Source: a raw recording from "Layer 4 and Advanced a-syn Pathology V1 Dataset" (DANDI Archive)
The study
Alpha-synuclein preformed fibrils, which seed Lewy-like aggregates, were injected into mouse primary visual cortex (V1), and neuronal calcium was imaged there in vivo months later, in layer 4 and at an advanced stage of pathology.

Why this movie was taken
It is one of many recordings, collected to follow V1 activity in spontaneous and visual stimulation runs. This is a spontaneous run in live Scnn1a-Cre:GCaMP8s mouse 1095, 3 months after injection; whether it received fibrils or was a control is not stated. Two-photon imaging of GCaMP8s, a calcium indicator mainly in layer 4 excitatory neurons, which brightens when they fire; aggregates are not labelled. Left: fluorescence, fixed contrast. Right: the same field as dF/F above each pixel's 30th percentile in this clip, black 0% to white +47%; fine speckle is noise, embossed edges are tissue motion. Raw rate 10 Hz; 4 frames averaged, so 0.4 s per frame, 150 frames, 0 to 59.6 s, excerpted from raw frames 969-1568 of 3000. Rigidly aligned, smoothed, resized from 512 to 320 px; no bleaching correction stated. Averaging blurs fast events. Spatial scale not recorded; orientation may be rotated or mirrored.

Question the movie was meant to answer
What calcium activity, if any, do the labelled V1 neurons show during a spontaneous run, and where and when?

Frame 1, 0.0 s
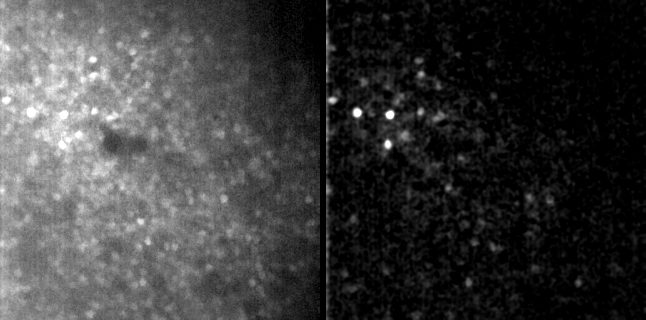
Layer 4 excitatory neurons are V1's main thalamic-input cells: they receive visual drive from the thalamus, excite one another and local inhibitory cells, and pass activity mainly to layer 2/3. In this awake or at least live mouse they carry GCaMP8s, so when a neuron spikes, calcium enters through voltage-gated channels, binds the sensor and brightens the soma, and the signal then fades as calcium is pumped out. With no stimulus being presented, firing must come from ongoing thalamic and cortical input, which in other work varies with arousal. In general, alpha-synuclein aggregates can disturb synapses and excitability, but this animal's treatment is unstated and no aggregates are labelled, so no effect of pathology can be read here.

At this moment, activity is sparse and local. Three somata near the unlabelled gap, probably a blood vessel or its shadow, are well above their own low baselines, and several neighbours are weakly raised, whereas most of the many labelled cells sit near baseline. The three were probably firing just before or during this 0.4 s average; whether they act together cannot be told from one frame. The dim far corner probably has less expression or poorer optical access, so its quiet is weak evidence of silence.

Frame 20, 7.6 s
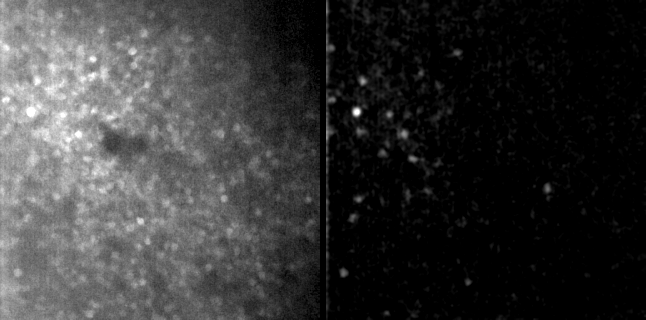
The layer 4 network stays sparsely active, but the set of active cells changes, and the three somata bright at the start do not keep acting as a unit. The lower one falls first, by 1.6 s, the middle one by 2.4 s, and the leftmost only slowly, reaching its low near 4.8 s. The middle cell is back at the display ceiling from 4.0 to 5.6 s and then drops by 6.4 s, the lower one recovers only partly, and the leftmost returns to the ceiling at 5.2 s and is still there now. That last cell was probably firing in repeated bursts, because GCaMP8s would otherwise have decayed over these seconds.

Other neurons join briefly: one above the group from 4.0 s, a distant cell beyond the gap peaking near 5.2 s, and one beside the gap at 5.6–6.4 s. All have since weakened as calcium was cleared.

The whole field also lifts diffusely at 1.6 s, dims at 2.4 s, and lifts twice more, at 4.0 and 5.2–5.6 s. The 1.6 s lift, the largest, comes with a sideways tissue shift, whereas the later two do not. Shared input to the neuropil could contribute, but so could a focus or blood-volume change, so they are weak evidence of synchrony.

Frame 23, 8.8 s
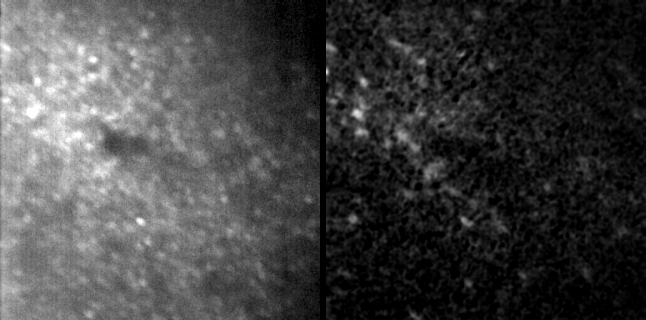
A few layer 4 neurons keep firing while the surrounding network becomes diffusely more active or shifts in focus, and then the tissue moves. The persistent leftmost cell stays bright through 8.4 s, which supports repeated firing. A soma beside the gap brightens at 8.0 s and is still raised at 8.4 s, so it probably fired a fresh burst. Just past the gap, a broad, soft-edged patch builds from 8.0 s onward, more like neuropil or out-of-focus cells than a single soma.

The weak field-wide lift begins at 8.0 s, before the motion is obvious. By 8.8 s somata are smeared along one diagonal, with dark-bright edges, so the brain probably shifted as the animal moved. In other work, movement and arousal raise V1 activity, which could explain the lift, but a slight focus change could too. Dimming of the leftmost cell and the new streaks at 8.8 s therefore cannot be read as firing changes.

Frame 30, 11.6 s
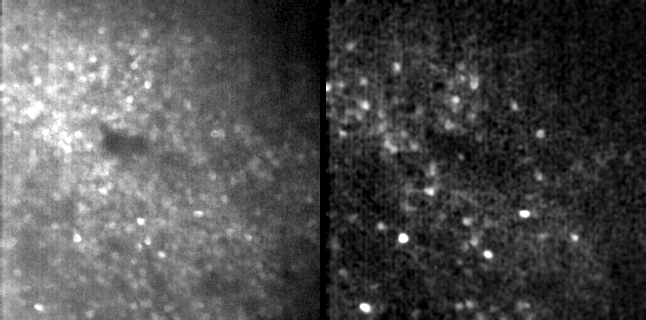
Layer 4 shifts from weak, diffuse activity to stronger firing in scattered individual neurons, first one or two at a time and then several within the same step. The smearing clears by 9.2 s, and a compact soma stands out within the broad patch past the gap, so that patch was not only neuropil or defocus. This cell fades by 10.4 s.

From 10.0 s a neuron near the far field edge and another on the gap's opposite side are bright. At 11.2 s at least four well-separated neurons past the gap, faint at 10.8 s, jump together, and another there and several in the dense region follow at 11.6 s. Such fast, compact rises at fixed places fit spike-driven calcium entry, and at 11.2 s the tissue had not measurably shifted. The edge cell stays at the display ceiling, probably through repeated spiking.

The clustered onsets are more than independent cells would be expected to produce, so shared thalamic or local drive is likely, though order within 0.4 s is unresolved and only a minority of labelled cells join. Arousal after the movement might raise that drive, but behaviour was not shown. The active cells are scattered and trace no travelling wave.

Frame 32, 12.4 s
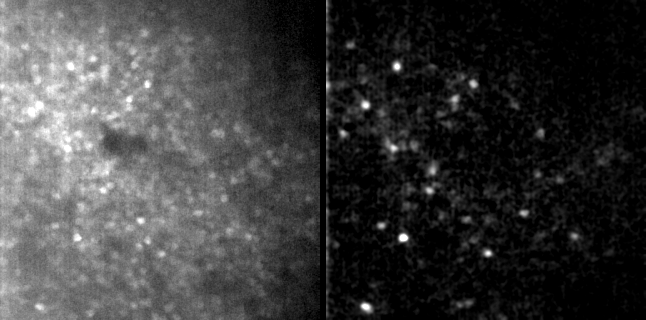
The diffuse lift across layer 4 collapses while individual neurons keep firing or take over, so soma activity is now separable from the shared background. The fall comes in two parts. By 12.0 s the unlabelled gap and the poorly labelled corner lose about 9% while the dense region loses only about 1%, which suggests a loss of scattered light or a small tissue movement rather than less firing. By 12.4 s the labelled tissue loses a further 4–5% while the gap does not change, which fits ebbing neuropil calcium better, though focus could add. A rise of about 4% remains around the gap and in the dense region, where active cells are most frequent, so some shared local input may persist there.

Against that falling background, two neurons on the densely labelled side of the gap brighten sharply by 12.0 s. One stays bright, probably through continued spiking, while the other partly fades by 12.4 s, as after a short burst. A third there stays strong at 12.4 s. Past the gap, one of the recently recruited cells declines in steps, consistent with calcium clearance, and its neighbour weakens less. The edge cell and another soma remain strongly bright, which supports repeated firing. Firing is again staggered and cell-specific.

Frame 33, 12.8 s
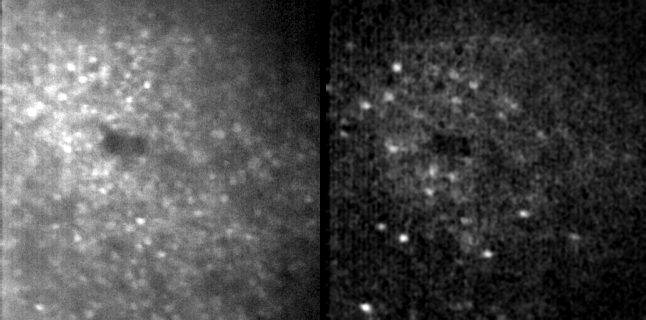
The field-wide signal across layer 4 rebounds within one 0.4 s step, while most cells already firing decay. The rise is about 6–8% in labelled tissue and reaches the poorly labelled corner. It also lifts the gap by about 5%, less than its surroundings but clearly, so part of it is scattered or optical light and not local firing. A dark strip opens at the field border at the same moment, so the tissue shifted sideways and perhaps in depth. Shared thalamic or cortical input entering neuropil could still contribute, because small dark pits mark spots that do not join the rise. This is therefore weak evidence for a population burst.

Against that background, a compact soma on the densely labelled side brightens between two active cells, and fainter ones appear beside the gap and farther across the field. The first is probably a newly firing neuron; the others could partly be cells entering focus. The long-active edge cell and several others stay in place but weaken relative to the tissue around them, consistent with slower spiking and calcium clearance, though defocus could add to it.

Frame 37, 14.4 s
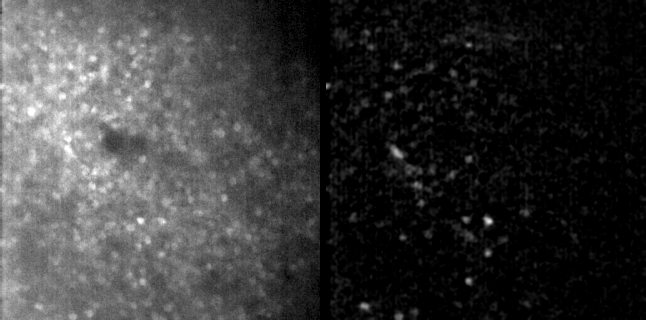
Layer 4 firing passes from one small set of neurons to another while the shared signal peaks at 13.2 s and then subsides. At 13.2 s, several somata on the densely labelled side of the gap brighten within one step. They fade by 14.4 s, as after a short burst, so this is at most a loose local cluster.

Past the gap, one neuron appears at 13.2–13.6 s and weakens after 14.0 s. Another jumps at 14.0 s and strengthens at 14.4 s, even as the background falls, so it is probably firing. The long-active edge cell keeps declining, consistent with slower spiking and calcium clearance.

Beside the gap, an elongated signal builds from 13.6 s, with a thin curved tail by 14.4 s. This may be calcium in a process or in adjoining cells.

The diffuse signal drops abruptly at 14.4 s, even in the gap and the dim corner, as the border strip narrows, so a focus or optical change probably contributes. Most of the dark pits are gone by 13.2 s, but a couple persist in place to about 14.0 s. They lie mostly on labelled somata rather than vessels, so they are probably quiet cells, or cells slipping out of focus, that do not share the lift.

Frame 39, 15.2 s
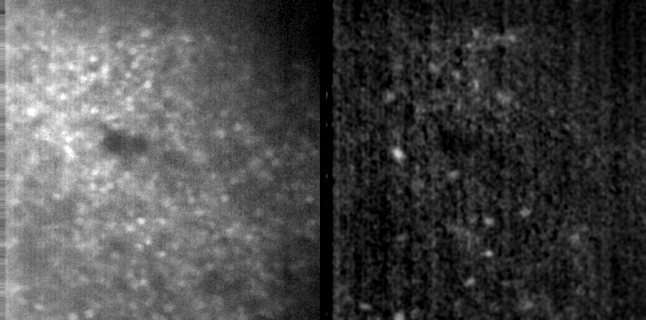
Layer 4's brief, cell-specific firing is mostly ending when another field-wide lift arrives. Past the gap, the neuron that had just strengthened drops sharply by 14.8 s and stays low even though the background rises, consistent with a short burst ending and GCaMP8s calcium clearing. Of two active cells at the field border beyond them, one fades while the other stays raised, so it may still be spiking.

Beside the gap, the elongated signal condenses into a compact bright spot by 15.2 s and its tail is lost. That favours one active soma, with calcium falling in an adjoining process or cell, though motion could hide the tail.

The lift starts faintly at 14.8 s and by 15.2 s covers the dim corner. It also reaches the gap, which gains about 5% against 6–7% in labelled tissue, so much of it is not local firing. The dark border strip widens with it, as at 12.8 s, which supports brain motion with a focus or optical change here; movement-linked arousal could add real neuropil activity. A soft patch beyond the dense cells is likewise ambiguous.

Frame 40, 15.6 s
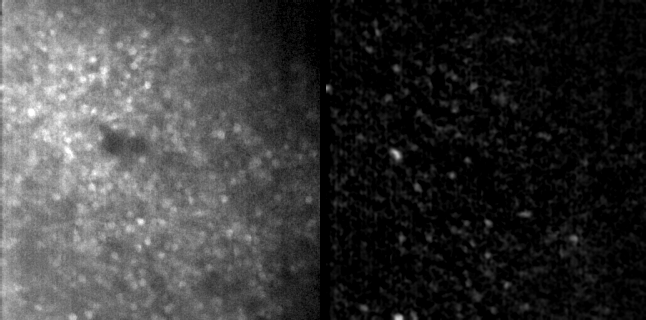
Layer 4 returns to sparse firing in a few neurons as the shared lift disappears within one 0.4 s step. GCaMP8s can lose much of a brief signal this quickly, so speed alone does not exclude a neuropil response. However, the fall includes the poorly labelled corner and coincides with narrowing of the dark border strip, so the brain probably moved back, with a focus or optical change. This reversal strengthens that reading over a population burst.

The neuron beside the gap and the one at the field border stay bright despite the fall, consistent with continued spiking. The former looks elongated again, so an active process or adjoining cell may still contribute, though motion could stretch it. Past the gap, several somata weaken and one nearly vanishes, but lost background and slowing activity cannot be separated here. The soft patch beyond the dense cells also fades largely with the background. A small spot near the gap becomes clearer but remains too weak to call a new burst.

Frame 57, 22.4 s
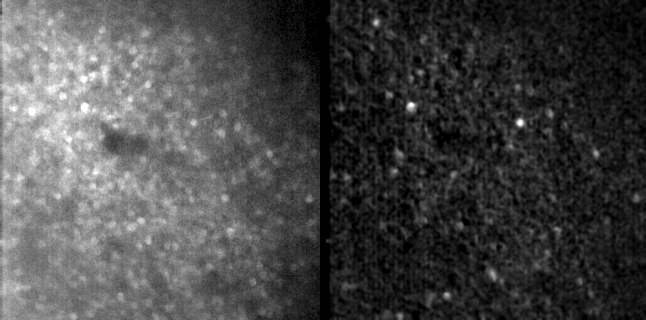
Layer 4 passes through a quiet spell with a few persistent neurons, then a small local cluster, then strong firing in different cells. By 18.0 s most cells and the background are near baseline, yet the cell at the field border climbs to the display ceiling and stays there until about 19 s, probably through repeated spiking, before its calcium mostly clears by 22.4 s. The elongated signal beside the gap dims in place, its stable shape favouring a real soma with an attached process or neighbour over motion.

Beside it, at least two adjacent somata become moderately bright by 19.2–20.4 s, over a weak local patch that could be shared input to neuropil; they have faded by 21.2 s. A lift at 20.8 s comes with a sideways shift and recruits few cells.

At 22.4 s two well-separated neurons stand out sharply, far above a renewed diffuse lift, so both were probably firing. The more distant one had already fired weakly near 17.6 s, whereas the other was near baseline until about 20 s. The lift again reaches the dim corner, but the gap gains only about 2–3% against 6–8% in the tissue. The border strip is little wider than at 16–18 s, when the background was low, so sideways displacement alone cannot make this lift; neuropil input or a focus change in depth remain possible.

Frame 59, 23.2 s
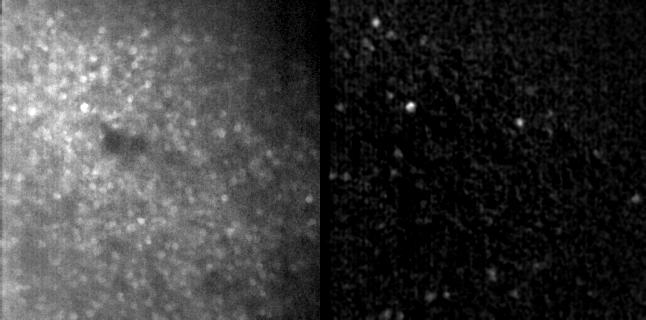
Two strongly firing layer 4 neurons outlast the shared lift, which mostly collapses between 22.8 and 23.2 s. The soma on the densely labelled side of the gap stays bright throughout and dims only slightly. With the background falling around it, that persistence probably reflects continued spiking, or a large calcium load still being cleared. The neuron past the gap holds through 22.8 s and then weakens clearly, as expected when a burst ends, although the lost background accounts for part of its drop.

A third soma, far off in the densely labelled region, stays bright as the background falls, and a weak signal appears beside it at 23.2 s. A cell near the opposite field edge is also still raised, so modest firing there is plausible. Several fainter somata fade with the background, so their decline cannot be separated from it.

The collapse is broad and recruits no population of cells, so it again fits a focus or optical change at least as well as ebbing neuropil input.

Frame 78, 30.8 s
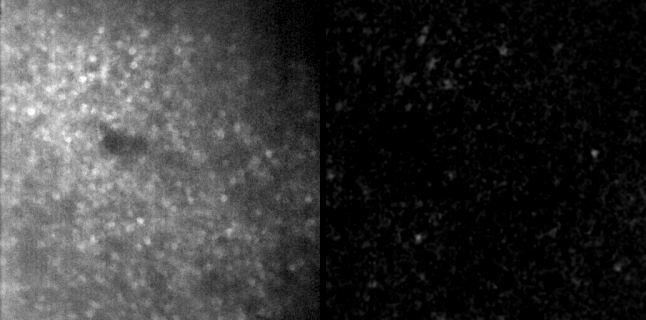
Layer 4 moves through overlapping rounds of sparse firing and then becomes nearly quiet. The two strong neurons do not decay smoothly. Both dim by 23.6 s, and at 24.8 s the one on the densely labelled side flares back almost to the display ceiling during a field-wide lift, while the one past the gap rises only modestly. Both are weak at 25.6 s. The one past the gap then fades away, whereas the other brightens again by 26.8 s, although the background is lower than at 24.8 s, so it probably fired repeated bursts. A close neighbour is raised by 27.2 s, and a few more somata on that side by 28.4 s. Shared local input could link them, but this remains a loose group, and most have faded by 29.6 s.

Another neuron fires briefly, peaking near 25.2 s and largely gone by 27.2 s. At 30.8 s one cell far past the gap and another below it remain modestly active.

The lifts at 24.8 s and 27.6–28.4 s come without border-strip widening. Sideways motion is therefore not their sole cause, which leaves neuropil input plausible along with a change of depth.

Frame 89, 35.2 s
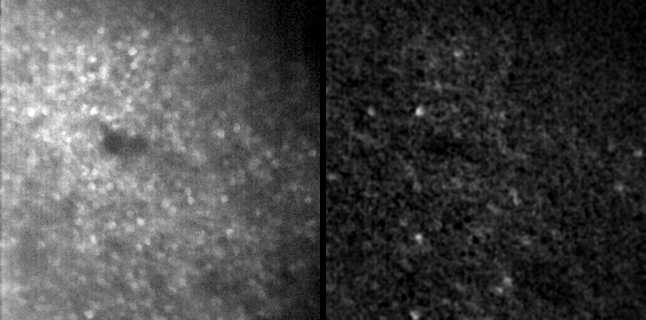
Layer 4 stays nearly quiet while one neuron below the gap fires more and more strongly, and then a field-wide lift arrives with a different set of cells. That neuron, already weakly active at 30.8 s, climbs to a strong plateau at 32.8–34.4 s with the background still low. Its gradual rise suggests sustained or accumulating spiking rather than one brief burst, and it weakens by 35.2 s as firing slows or calcium clears.

On the densely labelled side, a small group is weakly raised from about 32.8 s and fades by 35.2 s. The cell far past the gap fades, briefly returns at 34.4 s and is gone again.

At 35.2 s a compact soma near the gap rises sharply, probably firing, with another beside the dense region and a few toward the far field edge. The diffuse lift adds about 3–6% in the labelled tissue but only about 1% in the gap, and it is again pitted. The poorly labelled corner gains about 7%, as much as anywhere relative to its own dim baseline, so the lift is not confined to well-labelled neuropil. Little sideways shift accompanies it, but other somata blur or sharpen in raw fluorescence, so a focus change may contribute, and the fainter newcomers could simply be entering focus.

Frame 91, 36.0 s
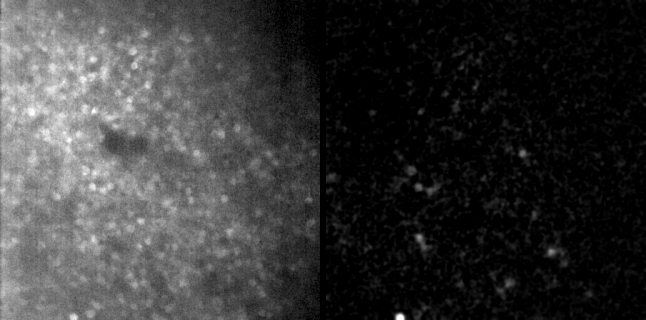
Layer 4 again hands its firing to a different set of neurons as the shared lift drains away over about 0.8 s. The soma above the gap and its neighbour in the dense region fade stepwise in place, as expected when bursts end and calcium clears, although background loss adds to the fall. The far-edge newcomers disappear with the background, so brief firing and a focus change remain inseparable for them.

Three adjacent cells just below the gap stand out by 36.0 s; one was faint from 35.2 s. Their brightening against a falling background favours real firing, perhaps through shared local input. Another cell past the gap also strengthens. At the field border, one neuron dims while its neighbour rises to the display ceiling, probably through strong spiking, though motion could reveal more of a cell cut by the border.

The lift subsides first on the densely labelled side. That unevenness argues against a uniform brightness change, but ebbing neuropil input and a tilted focus shift could both explain it.

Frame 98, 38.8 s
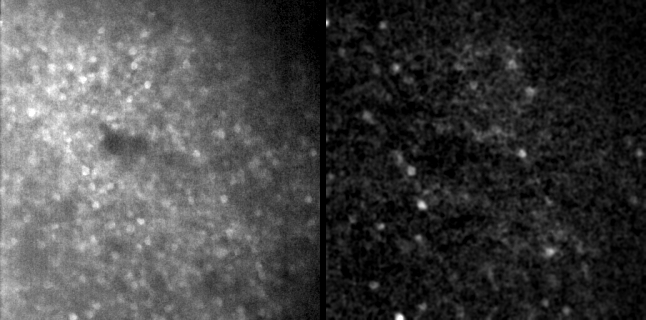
Layer 4 nearly falls silent, then several of the same neurons become active again with new partners as the shared signal returns. The three cells below the gap fade by 36.8 s along with most others, consistent with calcium clearing. Only the field-border neuron stays at the display ceiling throughout, while the background falls and rises. That favours sustained spiking over motion as the cause, although a cell cut by the border remains hard to judge.

From 37.2 s, two of the three cells recover, a small cluster on the densely labelled side joins them, and a neuron close to the border cell jumps within one step, probably with a fresh burst, then declines. The diffuse lift grows at 38.0 s, ebbs at 38.4 s and is stronger at 38.8 s. At that point a neuron just below the trio, only faint before, jumps sharply, probably with a fresh burst. Two earlier-active cells past the gap also strengthen, as do several in and beyond the dense region. Shared input could recruit them together, but the gap's edge softens at the same moment, so a focus shift may add to the weaker ones.

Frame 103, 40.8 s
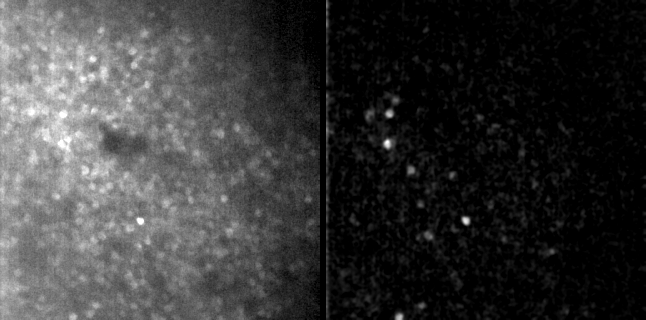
Layer 4 firing moves from the cells below the gap to a new group beside it, while the shared lift peaks at 39.2 s, ebbs, returns at 40.0 s and then collapses. The neuron below the trio is strong through 39.2 s but drops sharply by 39.6 s, as after a short burst. The trio's uppermost cell peaks later, at 40.0 s, so even these close neighbours fire out of step. The long-bright field-border neuron begins to dim from 40.4 s.

A neuron farther below, faint at 39.6 s, reaches the display ceiling at 40.0 s. It brightens strikingly in raw fluorescence too and stays strong, so it was probably firing intensely. Another below the gap peaks with it but largely clears by 40.8 s.

On the densely labelled side, several neighbouring somata appear by 40.0 s, and two strengthen and hold as the background falls. These two occupy the same places as two of the three somata that led at 0.0 s, so they are probably the same neurons firing again. Their persistence favours real firing, perhaps through shared local input. The 40.0 s lift could reflect the same drive in neuropil, but a focus change remains possible.

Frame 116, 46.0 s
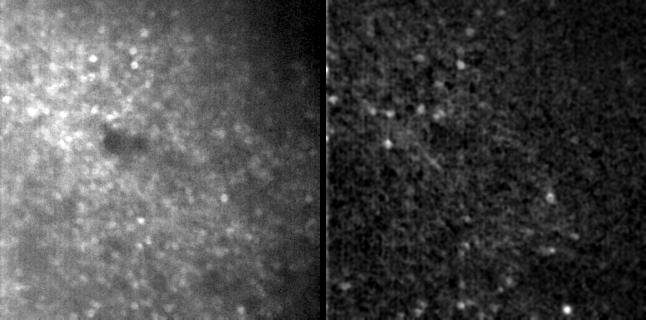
Layer 4 firing passes to a tight pair of neurons within the dense region, then to a neighbour, before a wider set joins during another field-wide lift. The pair, near baseline at 41.6 s, is strongly bright by 42.4 s and fades together through 45.2 s, as expected for near-coincident bursts followed by calcium clearance. Shared input or mutual excitation could link them. A soma between the pair and the gap rises as they decline and is clearest at 44.4–45.2 s, so even here firing is staggered.

The intense neuron below the gap brightens again at 42.4 s, probably with renewed spiking, then decays to near baseline by 46.0 s. A cell at the far border appears at 45.2 s and strengthens.

At 46.0 s, several somata around the gap brighten together, including one that had nearly faded. Diagonal streaks and dark pits appear too, so tissue movement or refocusing probably adds to this apparent recruitment; the thin line beside the gap could be a process coming into focus rather than one becoming active.

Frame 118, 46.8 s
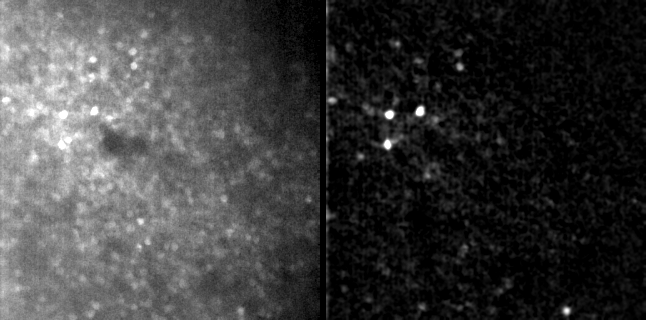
Layer 4 now produces its clearest near-coincident local firing of this stretch. Three neighbouring neurons on the densely labelled side of the gap, modestly to clearly raised at 46.0 s, all reach the display ceiling by 46.4 s and hold there at 46.8 s as the background collapses. Two of them are the pair that strengthened together near 40.8 s, now joined by a third nearer the gap, so some of these neighbours tend to fire in the same episodes. They stay compact and in place, and also stand out in raw fluorescence, so for these three the recruitment I partly put down to movement was probably real bursting. Shared input or mutual excitation could align them, but 0.4 s averages cannot resolve their order.

Short extensions flank the lowest soma and persist at 46.8 s, probably calcium in its proximal dendrites, or in adjoining neuropil. At 46.4 s one extension seems to run into the thin curved line beside the gap, which could be one long process; the line then fades with the lift, leaving a faint soma near its end, so refocusing could also explain it.

Past the gap, a soma bright at 46.0 s is lost over the next two steps, while the far-border neuron stays bright, probably still spiking.

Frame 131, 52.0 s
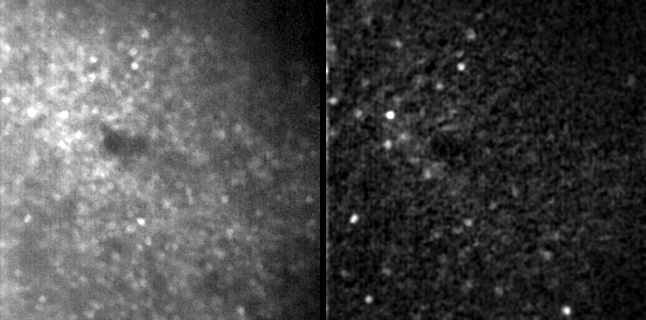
The three neurons that burst almost together now part ways, so their shared onset did not become sustained group firing. The one nearest the gap weakens from 48.4 s, is about half as bright by 49.6 s and is nearly gone by 51.6 s; the lowest holds at the display ceiling to about 50.0 s and falls only after that, as expected when spiking stops or slows and calcium clears. The third stays at the ceiling to 52.0 s, too long for one brief burst, so it is probably still spiking, as is the far-border neuron.

Well below the trio, two separate neurons join: one appears by 48.0–48.4 s and strengthens, while the other jumps at 49.2 s. A soma in the dense region flares at 50.0 s and again at 51.6 s; it is one of the pair that fired at 42.4 s.

The extensions beside the lowest soma fade by 47.6 s while it stays bright, but one side glows again as a soft patch from 49.2 s, with a new diffuse lift, and later resolves into a separate spot, so neuropil or a neighbouring cell now seems likelier than its dendrites. The stronger lift at 52.0 s brings streaks and dark-bright edges, so tissue motion probably contributes.

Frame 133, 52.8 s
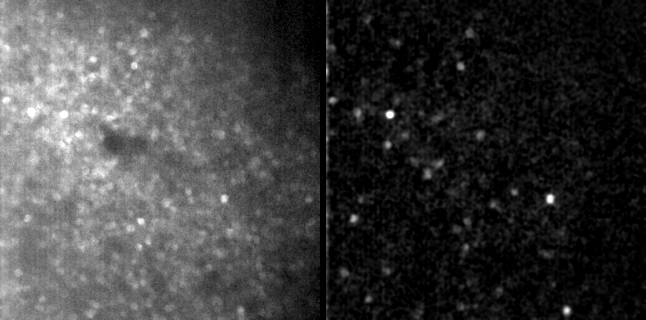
Layer 4 activity briefly involves a new local set of neurons, which fire out of step as the shared lift and motion streaks subside. Well below and past the gap, three neighbouring somata rise by 52.4 s. The middle one, only faint at 52.0 s, jumps to about the display ceiling and then drops sharply by 52.8 s, as after a short burst with rapid calcium clearance. The nearest to the gap's side rises modestly and fades, while the farthest keeps climbing to the ceiling and stands out in raw fluorescence, so it was probably still firing. Shared input or mutual excitation could link them, but the opposite trends at 52.8 s argue against a common focus change.

The persistent member of the earlier trio stays at the ceiling and the far-border neuron remains bright, both consistent with sustained spiking. The two neurons that joined well below the trio decline, as does one in the dense region, although background loss may contribute. A weak soma just past the gap emerges against that falling background, so modest firing is plausible.

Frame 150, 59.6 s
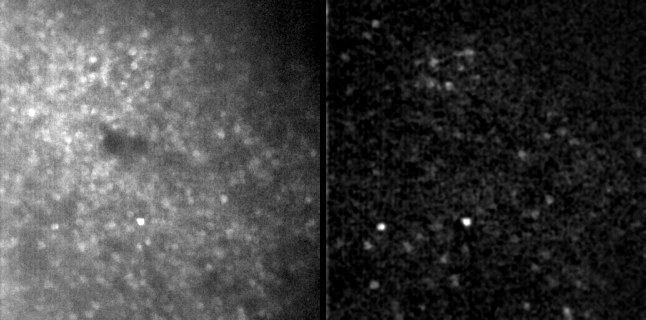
Layer 4 nearly falls quiet and then passes its firing to other neurons, while two long-lasting bouts end. As the background falls at 53.6–54.0 s, the persistent trio member dims and is weak by 55.2 s. The far-border neuron stays strong to about 56.0 s and fades to about half by 58.4 s, so its sustained spiking probably slowed and calcium cleared.

Field-wide lifts return at 54.8, 55.6 and 57.2 s, separated by near-baseline moments. Past the gap, one neuron jumps at 54.8 s and weakens over about 1.5 s. At 57.2 s the cell that had climbed to the ceiling at 52.8 s brightens again while a second, more distant neuron lights up from near baseline in the same step; both decline by 58.4 s, as after short bursts that shared input may have aligned.

Below the gap, the neuron that was intense at 40.0 s builds from 54.8 s, reaches the ceiling at 57.6 s, sinks by 58.8 s and returns to the ceiling by 59.6 s, so it fires in separate bouts. Another, farther toward the field edge, holds a moderate level and then climbs with it at 59.2–59.6 s.

A faint cluster in the dense region persists in place from about 58.8 s, which favours weakly active cells; the thin line there could be a process or motion. The minute ends as it began: sparse, mostly staggered, cell-specific firing.

